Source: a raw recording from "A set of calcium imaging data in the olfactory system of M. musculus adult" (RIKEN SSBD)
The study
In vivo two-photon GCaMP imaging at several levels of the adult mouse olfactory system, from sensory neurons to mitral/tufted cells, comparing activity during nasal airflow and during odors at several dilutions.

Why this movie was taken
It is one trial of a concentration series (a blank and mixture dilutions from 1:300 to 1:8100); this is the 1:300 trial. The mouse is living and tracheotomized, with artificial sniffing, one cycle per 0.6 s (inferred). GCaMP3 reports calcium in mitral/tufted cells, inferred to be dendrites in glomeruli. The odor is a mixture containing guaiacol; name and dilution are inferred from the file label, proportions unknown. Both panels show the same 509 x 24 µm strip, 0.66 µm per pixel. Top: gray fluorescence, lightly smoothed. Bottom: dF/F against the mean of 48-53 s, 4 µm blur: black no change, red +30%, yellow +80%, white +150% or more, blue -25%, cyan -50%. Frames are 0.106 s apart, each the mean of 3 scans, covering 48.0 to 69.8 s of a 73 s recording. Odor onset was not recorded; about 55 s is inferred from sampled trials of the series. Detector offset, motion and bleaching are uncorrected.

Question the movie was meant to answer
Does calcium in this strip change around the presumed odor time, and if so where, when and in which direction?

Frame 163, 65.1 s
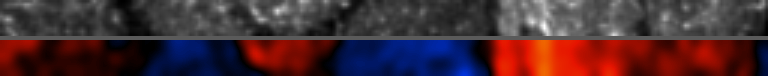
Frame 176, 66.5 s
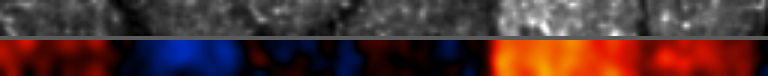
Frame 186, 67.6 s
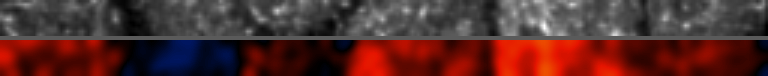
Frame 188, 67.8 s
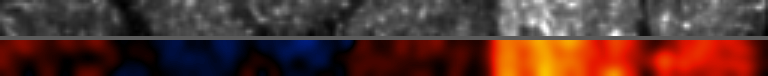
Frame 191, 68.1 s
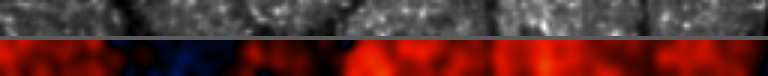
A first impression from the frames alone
A nearly silent glomerulus joins after presumed odor offset and keeps firing with each sniff. Glomerulus 6 shows little change for 7 s of odor, then rises from about 62.9-63.0 s and pulses between about 12 and 31% without fading to the end. Sniff locking suggests renewed phasic input, not slow indicator decay. The notes report it in all four odor trials and not in the blank. An off response that lasts many sniffs and is phase-locked suggests odor held its airflow drive in check, or that clean-air sniffs now carry a desorbing component or metabolite.

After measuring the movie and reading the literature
Quiet glomerulus pulses with each sniff after odor
In one mouse, a small processing unit of the smell centre that is slightly quieted during an odor became active around the inferred end of the odor in all four odor trials, pulsing with every artificial sniff near its old point in the sniff cycle, and lasting longer in the less diluted trials.

First, what could not be tested: stimulus and airflow traces are absent, pulse length is not varied, and sensory terminals were not imaged. 'Offset' is therefore inferred and the cause is open.

The observation holds. In 4 of 4 odor trials and 0 of 1 blank, glomerulus 6 rises by about 30% after the inferred odor end. At 1:300 it starts at about 62.9 s and pulses once per sniff to the end of the clip. An identically processed blank without a rise, small drift, and a bright neighbour beside a dark glomerulus 6 during odor rule out averaging, motion and spill; black level changes only the size.

Three details change. Glomerulus 6 is mildly suppressed early in the odor, by 7-15%, rather than silent. The response fills the glomerulus. And persistence to the clip's end is true only of 1:300; the others fall to half by 69.3, 66.1 and 65.1 s.

The added measurement is sniff phase. After odor, glomerulus 6 pulses 1.9-3.3 fold harder, at a phase within 20 degrees of its old one, or 31 with fitted frequency, in 4 of 4 trials; blank drift reaches 17 degrees. Suppressed glomerulus 1 does likewise. During odor, driven glomeruli are displaced by 39-123 degrees in 11 of 11 testable cases. This leans towards return of the usual rhythm rather than new ligand drive. But excited glomeruli 2 and 4 also come back near their old phase, so phase return is not a mark of suppressed glomeruli, and blank glomerulus 1 also strengthens late. The argument is moderate, not decisive.

Timing fits offset: glomerulus 1 begins release 6.24 s after onset in 4 of 4, and glomerulus 6 follows by 0.1-1.2 s. A fixed onset latency is unlikely but not excluded.

Simple rebound is incomplete. The weakest early suppression, at 1:300, precedes the longest tail. Lingering odor or adaptation may set duration, but dilution probably coincides with trial order, so even the dose effect is uncertain. Both of the reader's ideas stay open; I favour airflow drive held in check, at about 55%.

Offset responses in suppressed mouse glomeruli lasting seconds are already in print (PMC13066794), as are OFF and rebound cells among juxtaglomerular neurons (PMC3578271). Left as possibly new are phase and dose-ordered duration, in one mouse, one strip and one trial per dilution. The likely source paper could not be opened and may already show this trace.

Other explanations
1. Residual or desorbing odor component, or metabolite, exciting g6 on clean-air sniffs (about 30% alone; may also set the duration). For: the tail lengthens with odor strength across 4 trials, as does that of g5; the 1:300 rise is the latest (7.4 s after onset versus 6.3-6.8 s); in 1:2700 g6 is already slightly raised before offset. Against: g6 is not strongly excited during odor in any of 4 trials, even 1:8100, and its phase is near its old one while driven glomeruli are displaced during odor.
2. Fixed long latency from odor onset (about 6%). Not excluded, because pulse length seems constant (g1 release 6.24 s after onset in 4 of 4). Against: coincidence with g1 release and with the fall of g2 and g3, and a g6 latency that varies by 1.1 s.
3. Valve or airflow change at offset (about 6%). The blank g4 has transients near 56 and 62 s, so valve or flow events or trace odor are likely. Against: blank g6 does not rise; sniff frequency unchanged; dose-ordered duration.
4. Bleed-through, drift, bleaching, averaging or display (about 2%): tested and rejected.
5. Slow GCaMP3 decay (about 1%): no earlier peak, and pulses grow.

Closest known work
PMC13066794 (iScience 2026; passages opened): nearest. Mitral/tufted glomerular GCaMP6f in awake mice, 5 s single odors including acetophenone. Same: offset responses anticorrelated with odor responses, mention of rebound excitation of glomeruli after suppression during odor, long persistence, release of inhibition proposed. Left as possibly new here: sniff phase of the offset response under controlled sniffing, and its duration across a dilution series; the authors state that mixtures and concentration remain untested, and the passages read show no sniff-phase analysis.
PMC3578271 (opened passages): juxtaglomerular neurons with OFF responses whose latency tracks stimulus duration, and odor-inhibited cells, 4 of 7 with rebound firing. Differs: interneuron cell bodies; no sniff phase in passages read.
PMC6397952 (opened passages): mitral/tufted cells responding to concentration decrements per sniff. Differs: spikes, not seconds-long glomerular tails.
PMC8059884 (opened passages): suppressive mitral/tufted calcium signals nearly always accompanied by suppressed glutamate input; prolonged increases returning slowly to baseline after offset are also described; no rebound seen in passages read.
PMC7378796 (opened passages): sniff phase of sensory and mitral/tufted signals; no offset responses seen in passages read.
PMC3610170 (opened passages): apparent offset responses in awake mice can come from sniff bursts; artificial sniffing argues against that here.
Patterson et al. 2013 (odor afterimage): seen only as a citation; PMC3761593, an id guessed from memory, was not in the open collection.

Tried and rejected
- My earlier claim that phase separates suppressed from odor-excited glomeruli: failed when g2 and g4 were added; they return near their old phase in 3 of 3 and 4 of 4 testable trials.
- Bleed-through from g5: g5 bright while g6 dark; odor-period slope of g6 on g5 0.05-0.07 in the two trials tested.
- Motion, repeated frames, saturation, black level: rejected.
- Local spots facing g5: not borne out.
- Rebound graded with depth of suppression: order is wrong.
- Sniff-rate change at offset: not seen.
- Clean dose series: doubtful. File numbers 9, 10, 11 follow 1:900, 1:2700, 1:8100, so dilution probably follows trial order, and adaptation or rundown could mimic a dose effect. g1, g3 and g4 respond almost alike over 27 fold, g5 falls and g2 grows with dilution; the name 'Acp-Gua-mixture' suggests one component may have been constant (inference).

